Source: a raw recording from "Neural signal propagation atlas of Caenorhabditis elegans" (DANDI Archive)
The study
The authors stimulate single head neurons of immobilized, awake C. elegans one at a time with a cell-sized two-photon spot, usually about every 30 s, while imaging calcium across the head, to measure how activity propagates between neurons and compare this with the anatomical wiring.

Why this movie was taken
It is one excerpt from a large collection, not chosen for what it shows, and may be uneventful. Young adult, worm 90, wild-type background (AML462), with nuclear GCaMP6s (brighter = more calcium) and the light-activated actuator GUR-3/PRDX-2 throughout its neurons. Left: fluorescence; small spots are neuronal nuclei, much larger blobs are probably not neurons. Right: dF/F against the first 7 s, orange up, blue down, saturating at ±60%, each frame averaged with the one before. Pulses: IL2VR, 7.5–8.0 s (ring 47% from left, 79% from top of each panel); AVHR, 41.2–41.7 s (51%, 54%). The ring marks the aim from 3 s before a pulse and is red during it. Maximum projection of about 25 planes, 2 volumes/s, 0–58.99 s; scale not recorded. No motion or bleaching correction: movement gives paired orange and blue edges, overlapping nuclei merge, and a flash only during a pulse may be laser artefact.

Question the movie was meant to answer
Does calcium change in the targeted neuron or in others after each pulse, where, when and in which direction?

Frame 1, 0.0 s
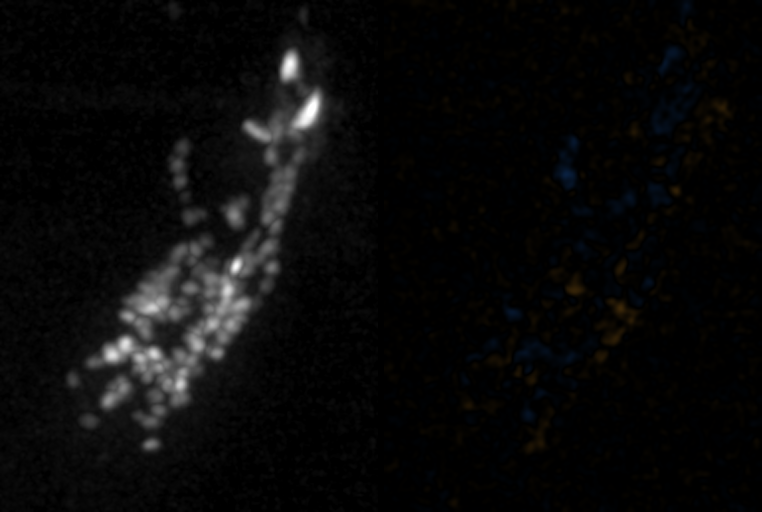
This is the head nervous system of an awake, immobilized adult worm. Its neuronal cell bodies are packed into ganglia around the nerve ring, where their processes meet. IL2VR belongs to the anterior ganglion, so the nose probably lies toward the lower-left end of the cluster, with AVHR behind it. The large bright bodies at the far end are probably not neurons.

IL2 neurons are ciliated, cholinergic sensory cells of the lips, while AVH is an interneuron pair with processes in the nerve ring. Many worm neurons signal with graded potentials, through chemical synapses, gap junctions and secreted peptides. Light acting on GUR-3/PRDX-2 should depolarize one chosen cell and let calcium in. Nuclear GCaMP6s then reports that rise, smoothed and delayed, there and in any neuron the signal reaches.

For now the network is unstimulated, more than 7 s before the IL2VR pulse. Neurons differ in brightness, but resting fluorescence mixes expression level with calcium, so bright nuclei need not be active ones. Faint, scattered departures from baseline in both directions, including a weakly raised group in the midst of the head neurons, fit modest spontaneous activity, noise or slight movement. No strong, coordinated calcium event is under way.

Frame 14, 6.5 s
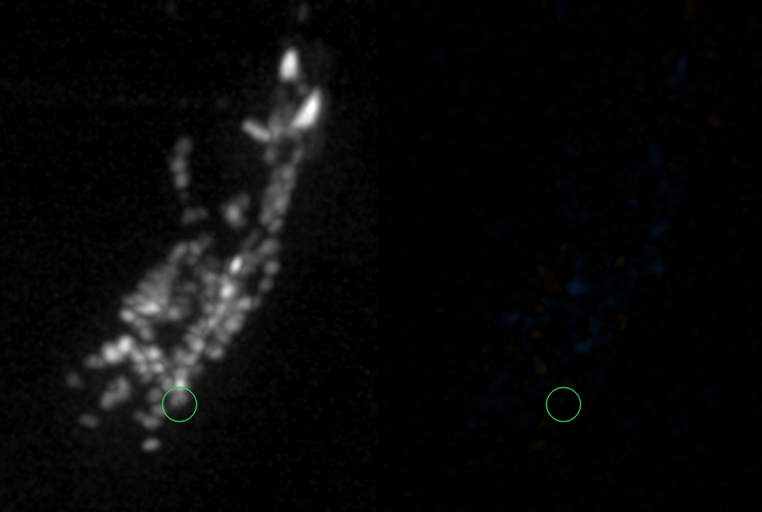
The head network is mostly quiet before the IL2VR pulse, but not fully at rest. The aim is now marked on IL2VR in the anterior ganglion. The nucleus just behind the centre of its spot, probably IL2VR itself, stays within a few percent of baseline, with one second to go before light.

In the mid-head group that was weakly raised at the start, one nucleus dims steadily from about 1.0 to 6.5 s, from roughly a quarter above its mean for these seconds to a quarter below it. Some neighbours drift down less. A smooth fall over seconds, while the head as a whole keeps its brightness, fits a neuron becoming less active better than noise or bleaching. By contrast, the separate chain of nuclei flickers up and down between volumes, which is more likely noise or slight movement in depth.

These seconds are themselves part of the reference, so a decline under way here will continue as an apparent dip after the pulse and must not be credited to it. A constant graded potential or brief, weak inputs could also go unseen.

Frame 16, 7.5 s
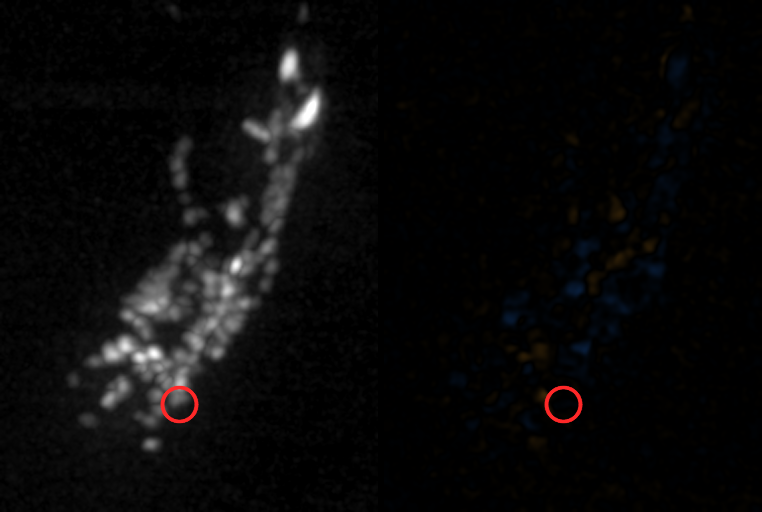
The pulse on IL2VR is only starting, and the target has not yet responded: its nucleus stays at baseline. That is no evidence of failure. GUR-3/PRDX-2 must first be activated by light, the cell must then depolarize and admit calcium, and that calcium must reach and bind GCaMP6s in the nucleus, while averaging with the preceding frame would halve any new rise.

Elsewhere, weak rises and dips are more widespread, lying side by side through the mid-head ganglia and even along the large, probably non-neuronal bodies behind them. This pairing fits a small shift of the head, although the nuclei stay well within a tenth of their own width of their earlier positions. The mid-head dip has another source: its clearest nucleus has been dimming since about 1 s and simply continues down. That decline in activity began some 6 s before the light, so IL2VR cannot have caused it.

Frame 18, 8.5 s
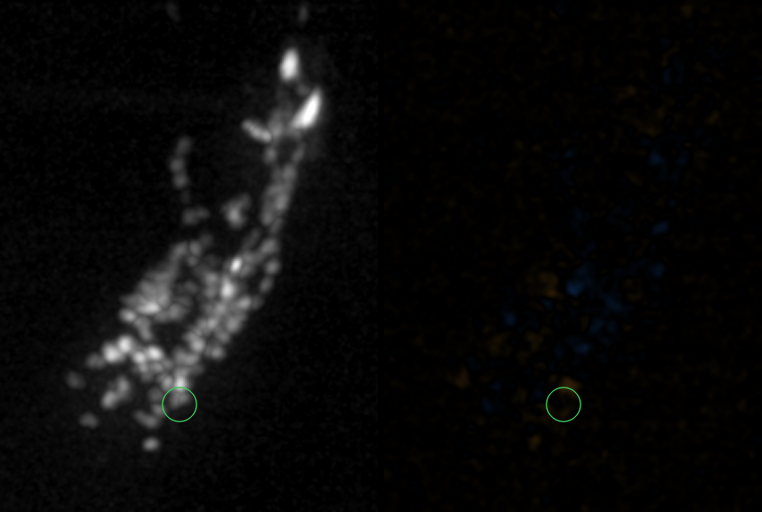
IL2VR shows no response yet. The pulse has ended, and the nucleus just behind the centre of its spot is only about 5% above baseline at 8.0–8.5 s, within its ordinary scatter. The weak rise at the posterior edge belongs to a separate, brighter neighbour just outside the spot, and that neighbour was already drifting slightly upward before the light. A faint brightening across the whole field at 8.0 s, including empty space around the head, is probably stray stimulation light and is carried into the averaged signal at 8.5 s.

Calcium entry through GUR-3/PRDX-2 can take longer than this to show. In other recordings of this dataset, targeted nuclei began to rise roughly 1–4 s after a pulse and kept building for several seconds, so the next few seconds are the real test.

No spread to other neurons is convincing. Weak dips persist among mid-head nuclei, but they predate the pulse, so they are not evidence of inhibition by IL2VR.

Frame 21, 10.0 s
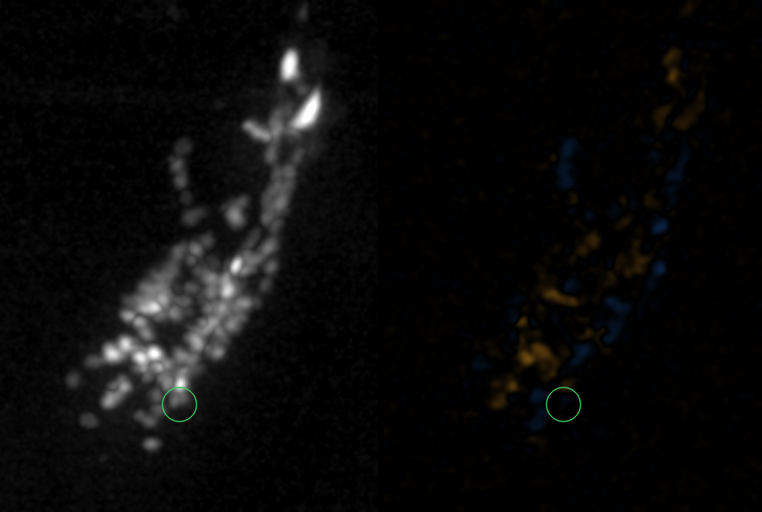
The head is probably moving or deforming slightly, rather than passing a calcium wave outward from IL2VR. Between 9.0 and 10.0 s, rises strengthen through the middle of the ganglia and over the large, probably non-neuronal bodies, while dips run along one flank of the head and through the separate chain of nuclei on the other side. Such a broad, simultaneous pattern, reaching non-neuronal structures, fits a slight tilt or change in depth; the sideways displacement is only a small fraction of a nucleus. Whether the worm's muscles or passive drift caused it cannot be told.

IL2VR still shows no response. Its nucleus is slightly below baseline two seconds after the pulse, and the weak rise just behind the spot stays in the brighter neighbour without growing. The strongest rise is in a cluster of nuclei beside the target in the anterior head. Real calcium entry there remains possible, but it would have to outlast the movement pattern to be believed.

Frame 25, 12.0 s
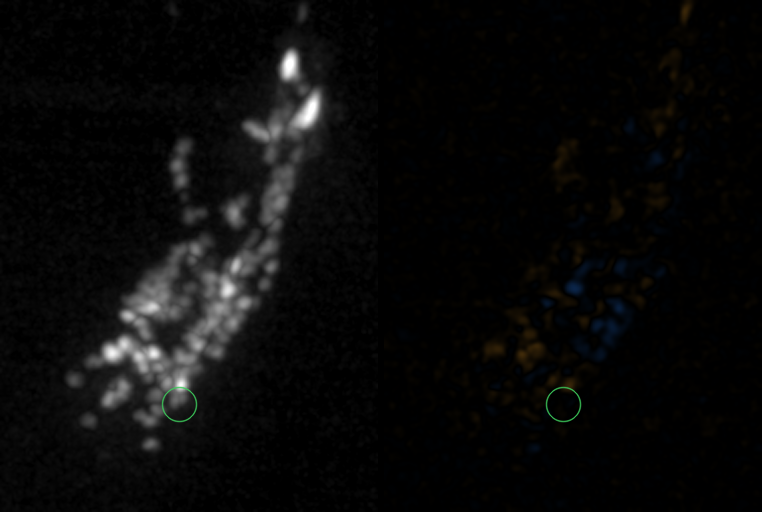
The head is settling from its brief deformation, leaving a smaller, steadier set of calcium changes. By 11.0 s the dips along the outer flank have mostly faded, and the separate chain of nuclei has gone from dip to slight rise, as expected if the tissue moves back. The rise in the anterior cluster beside IL2VR has weakened over the same two seconds, so much of it was probably movement, although a faint remainder could be real calcium.

A group of mid-head nuclei, and one distinct nucleus beside it, stay dimmer through 12.0 s. The distinct nucleus is now about 30% low and has been falling since the first seconds of the recording. A whole nucleus dimming this far, with little sideways displacement, fits calcium falling as a neuron becomes less active, though a change in depth could contribute. Because the fall predates the pulse, inhibition by IL2VR is not shown.

IL2VR's own nucleus remains near baseline four seconds after the pulse. The weak rise at the posterior edge of its spot sits in a brighter neighbour that was drifting up beforehand, so it does not support a response.

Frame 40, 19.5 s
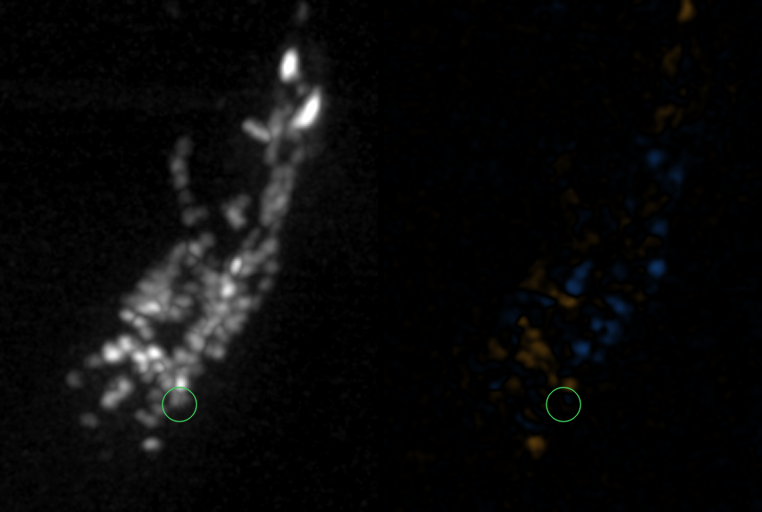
The head network has settled into a lasting, patchy pattern in place of any wave spreading from IL2VR. The separate chain of nuclei is dim at 16.0 s, raised at 18.0 s and near baseline at 19.5 s, but it flickered this much before the pulse too, so it probably reflects small changes in depth or noise. IL2VR's own nucleus stays near baseline. The brighter neighbour just behind its spot fluctuates but averages about 15% above baseline, a slow change that was starting before the light and is not a response of the target.

The dips are steadier. Mid-head nuclei stay low, and several discrete nuclei along the outer flank join them from about 13 s and remain low. Calcium is probably falling there as these neurons become less active. Bleaching is a poor explanation because the head as a whole hardly dims; slow drift in depth could contribute, and inhibition by IL2VR remains unproven. The anterior cluster beside the target and the frontmost nucleus brighten around 14.5–16.0 s, fade, then partly recover, so movement may be shaping their rise.

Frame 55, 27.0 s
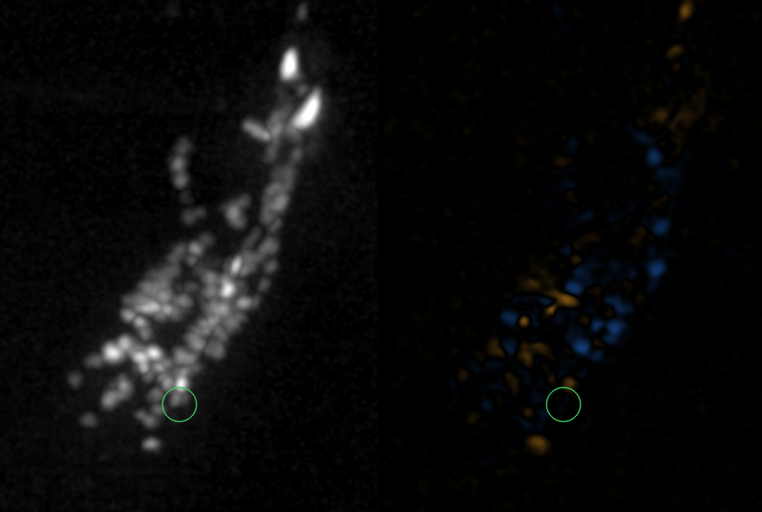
The head network is settling into a slow, uneven fall in calcium rather than producing a late response to IL2VR. Mid-head nuclei and separate nuclei along the outer flank stay low throughout, and the mid-head group deepens slightly by 24.5–27.0 s. One distinct mid-head nucleus is now about 45% low, and the clearest flank nucleus about a third. Because these nuclei dim as whole spots while the head keeps its overall brightness, their tonic activity may be easing; bleaching should dim the head more evenly, but a slow shift in depth could still contribute.

Rises in the anterior cluster peak at 21.0 s, almost fade by 24.5 s and return at 26.0 s, while the separate chain of nuclei dims briefly at 21.0 s, so small movements probably continue. A mid-head streak strengthens beside the dimmed distinct nucleus, which could be displacement or opposite changes in neighbouring cells. The frontmost nucleus is steadier, staying raised throughout, and could hold more calcium.

IL2VR's nucleus remains near baseline nearly 20 s after the pulse. The weak rise just behind its spot belongs to a brighter neighbour and does not build, so neither a response nor spread is established.

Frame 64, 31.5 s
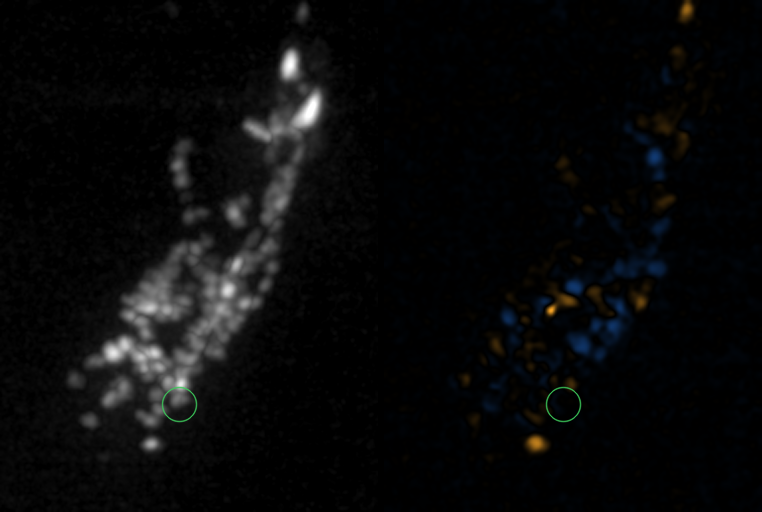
The frontmost head neuron probably holds more calcium than at baseline. Its isolated nucleus brightens further between 28.0 and 28.5 s, to about 80% above baseline, and stays raised through 31.5 s, as a whole spot that neither spreads nor moves appreciably. The anterior cluster brightens at the same moment but fades by 31.0 s, so the frontmost nucleus does not simply follow it. Spontaneous activity or sensory input could sustain such a rise, though a change in depth could also contribute. A step over 20 s after the pulse is weak evidence for input from IL2VR.

The cluster's rise coincides with a dip in the separate chain of nuclei, and both reverse by 31.0 s. These two often change oppositely from volume to volume, which favours small recurring movements in depth. Mid-head and flank nuclei stay low, at or near their lowest so far, so the fall in their activity has not reversed; new rises beside them at 31.0–31.5 s may include displacement. IL2VR's nucleus remains near baseline, and the brighter neighbour just behind its spot stays weakly raised without building.

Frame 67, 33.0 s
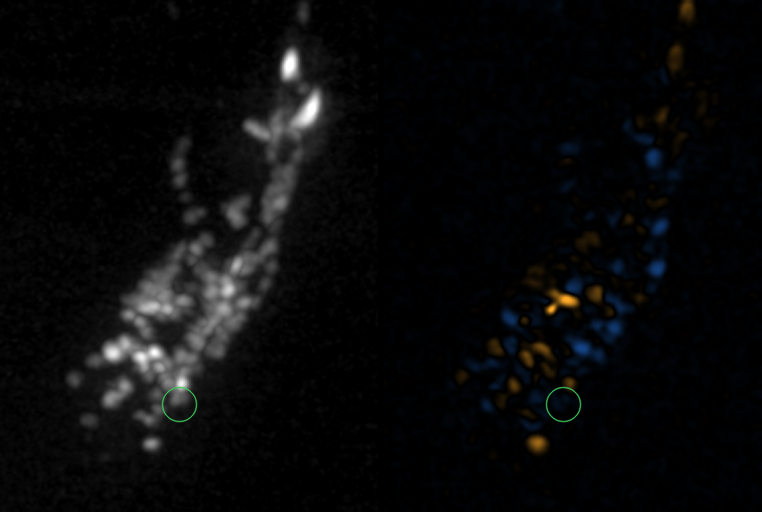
The head most likely shifts slightly between 32.0 and 33.0 s, on top of calcium levels that otherwise hold. The anterior nuclei reach their largest sideways displacement, still only about a sixteenth of a nucleus. At the same time the anterior cluster beside IL2VR brightens and the separate chain of nuclei turns from a rise to a faint dip by 33.0 s. The chain is still raised when the cluster brightens, so a single rigid shift does not explain everything; uneven deformation of the head could, as could some real activity in the cluster.

The mid-head streak also strengthens at 32.5 s and holds through 33.0 s. Calcium may be rising in one or two neurons there, but the coincident shift keeps movement likely. The mid-head dips stay close to their deepest, with one distinct nucleus still about 40–50% low, and discrete flank nuclei stay low as well. Such large losses from whole nuclei are hard to produce by so small a displacement, so a lasting fall in their activity is credible, though depth is not measured.

The frontmost neuron remains raised without building further. IL2VR's nucleus is slightly below baseline, giving no sign of a late response.

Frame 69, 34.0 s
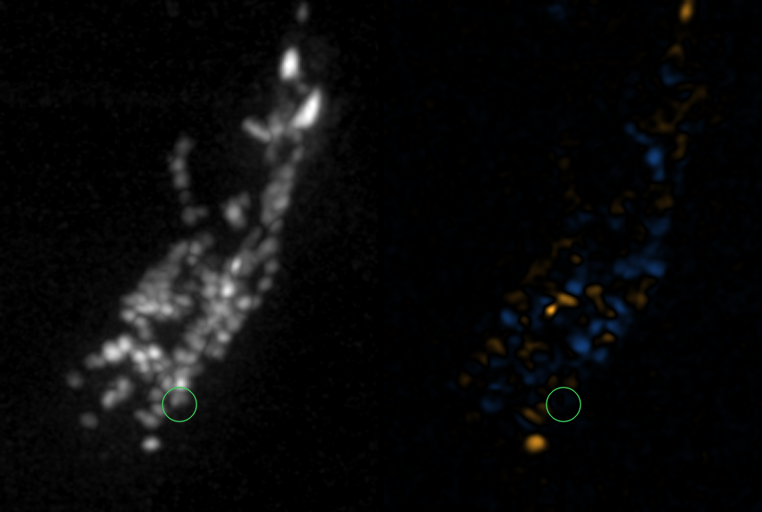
The head network begins to change direction at 33.5–34.0 s. One of the low nuclei along the flank turns from about 20% below baseline to well above it within a second, and the broad mid-head dips shrink by about half. A neuron in the flank group probably becomes active while others stop declining. The head also relaxes from its latest displacement now, so movement may sharpen the step. This is 26 s after the IL2VR pulse, so a spontaneous change is likelier than an evoked one.

The anterior cluster beside IL2VR fades steadily between 33.0 and 34.0 s, and the separate chain of nuclei returns from its faint dip to about baseline, consistent with the relaxing shift. The mid-head streak also weakens, though its small tip stays bright. The distinct dimmed nucleus beside it is still about 40% low.

The frontmost neuron stays raised through the rearrangement, so elevated calcium there remains credible. The brighter neighbour just behind IL2VR's spot has nearly lost its weak rise, and IL2VR's nucleus remains near baseline, again giving no support for a response.

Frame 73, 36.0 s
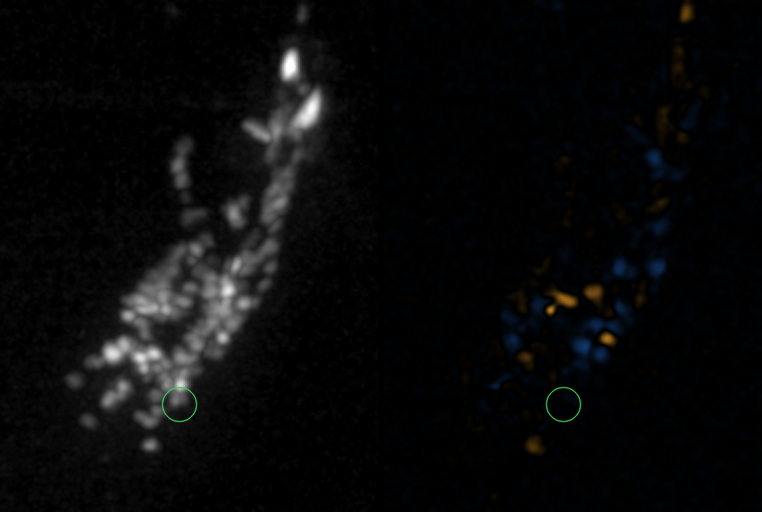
The head network is reversing, with several neurons gaining calcium together between 34.0 and 36.0 s. The flank nucleus that turned upward at 34.0 s keeps brightening, a mid-head rise condenses into a round spot by 35.5 s, and the distinct mid-head nucleus that had been dimming since the first seconds recovers from about 40% low to baseline by 36.0 s. The broad mid-head dip also shrinks toward baseline. This is the largest network-wide change so far and comes about 27 s after the only pulse, so a spontaneous shift in activity is the likeliest cause. The head moves back slightly over the same seconds, but by only a small fraction of a nucleus, which alone should not reverse whole nuclei so strongly; a change in depth could add to it.

Other low flank nuclei remain low, so the reversal is not shared by every cell. The mid-head streak persists.

The frontmost neuron stays raised until 35.5 s, then dims abruptly at 36.0 s as rises in the anterior head fade. GCaMP6s usually decays more gradually, so that step favours a brief change in depth. IL2VR's nucleus remains near baseline, with no late response.

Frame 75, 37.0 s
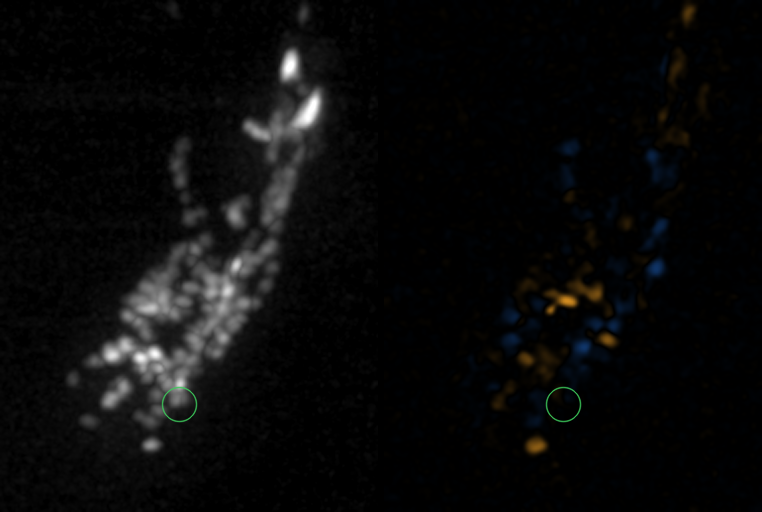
A mid-head neuron that had been low is now gaining calcium above baseline. Its nucleus, beside the streak, passes from baseline at 36.0 s to about 30% raised at 36.5 s and stays raised at 37.0 s. It joins the mid-head rise that looked like one round nucleus, so the rise spreads into a band of neighbouring active cells. The rise continues the recovery of the preceding two seconds, with no light delivered since 8.0 s, and is probably spontaneous.

Small movement continues alongside it. The separate chain of nuclei goes from a small rise at 36.5 s to a dip at 37.0 s, as the anterior cluster weakly brightens, and the frontmost nucleus regains its rise. The frontmost nucleus has now dimmed and recovered within about a second, so its depth probably varies, although raised calcium underneath remains likely.

The streak stays strong throughout, making a sustained calcium rise there somewhat more credible. The raised flank nucleus also persists, while some low neighbours fade. IL2VR's nucleus stays near baseline, still without a late response.

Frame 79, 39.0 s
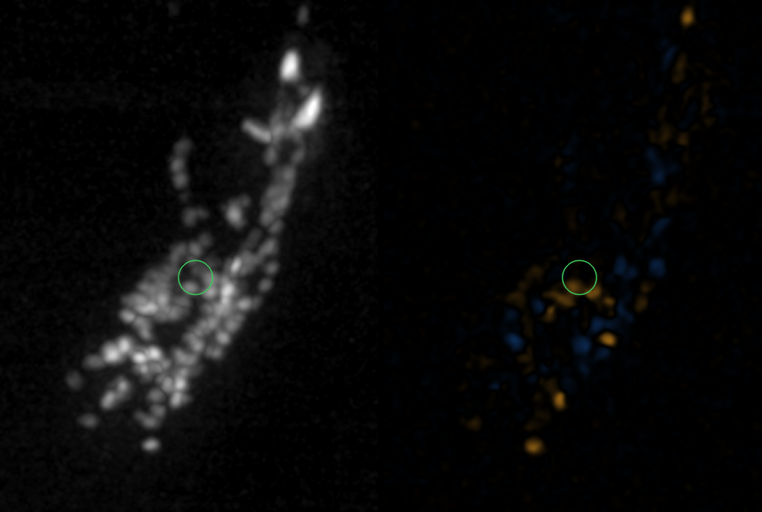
Two neurons at the two aimed spots are becoming active without any light. The aim has moved to AVHR in the mid-head, still unstimulated with about two seconds to go. The nucleus in the anterior half of its spot, the likeliest target because the spot's centre is nearly dark, is the one that recovered from its long dip and is already about 35–45% above baseline at 38.0–39.0 s. Any AVHR response must be judged against this earlier rise.

IL2VR's own nucleus, flat until about 37 s, rises to roughly a third above baseline at 38.5 s and nearly half at 39.0 s. It sharpens into a whole bright spot with little displacement, so real calcium entry is likely. It comes about 31 s after the pulse, following a long flat interval, so spontaneous activity or input from other neurons is far likelier than a delayed response to light.

Small movement still contributes, as the separate chain of nuclei returns from a dip to about baseline while the anterior cluster fades. The mid-head streak weakens, whereas the raised flank nucleus persists beside low neighbours.

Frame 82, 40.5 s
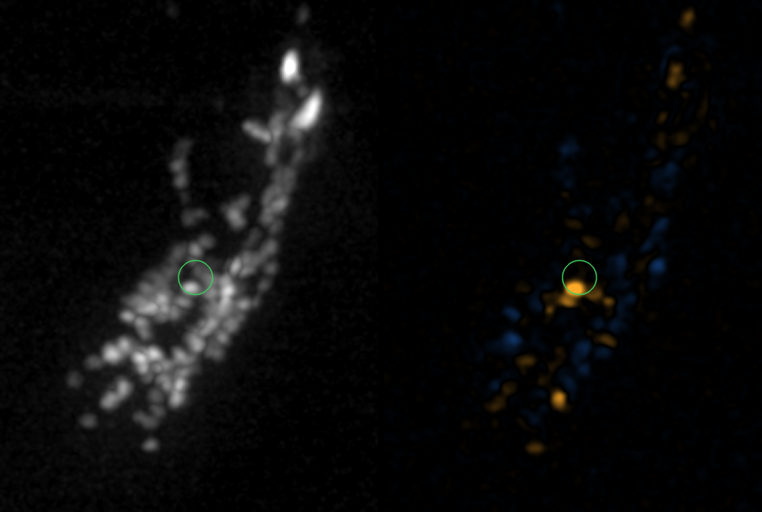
The neuron in the anterior half of AVHR's spot is strongly active before any light reaches it. Its nucleus, which began recovering around 34 s, climbs from about 40% above baseline at 39.0 s to roughly double it by 40.5 s, and now stands out in the fluorescence itself, as expected if calcium enters over seconds and GCaMP6s follows. With the pulse still about 0.7 s away, this cannot be a light response. The last step is probably exaggerated, because one of the large, probably non-neuronal bodies brightens in the same volume, pointing to a brief change in depth. The nucleus may be AVHR itself or a neighbour.

IL2VR's nucleus also keeps rising, to about 50–60% above baseline by 40.0–40.5 s. Two previously separate targets are therefore raised together in the same few seconds without stimulation, so spontaneous network activity, perhaps with shared input, is a likely cause.

Movement still contributes: the separate chain of nuclei dips again by 40.0 s, and the frontmost nucleus dims at 40.5 s. The raised flank nucleus is weakening, so its rise looks like a transient that is now decaying.

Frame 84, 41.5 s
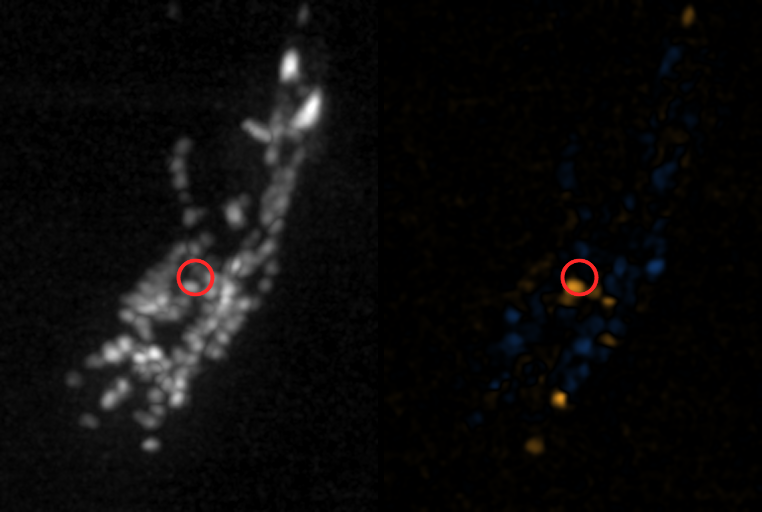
The neuron in the anterior half of AVHR's spot is still strongly active as the pulse begins, and light has not visibly changed it. Its nucleus looks less prominent at 41.0–41.5 s, but one of the large, probably non-neuronal bodies dims in the same volumes. These two have flickered together throughout the recording although one is probably not a neuron, so the apparent fall is mostly a small change in depth. Allowing for this shared flicker, the nucleus remains about 85–90% above baseline. Any AVHR response must now exceed this high plateau.

The frontmost nucleus also dims at 41.0 s and recovers at 41.5 s, again suggesting slight movement. IL2VR's nucleus stays roughly 50–70% above baseline through these volumes, which supports sustained calcium there, probably spontaneous because it began before this pulse and about 30 s after its own.

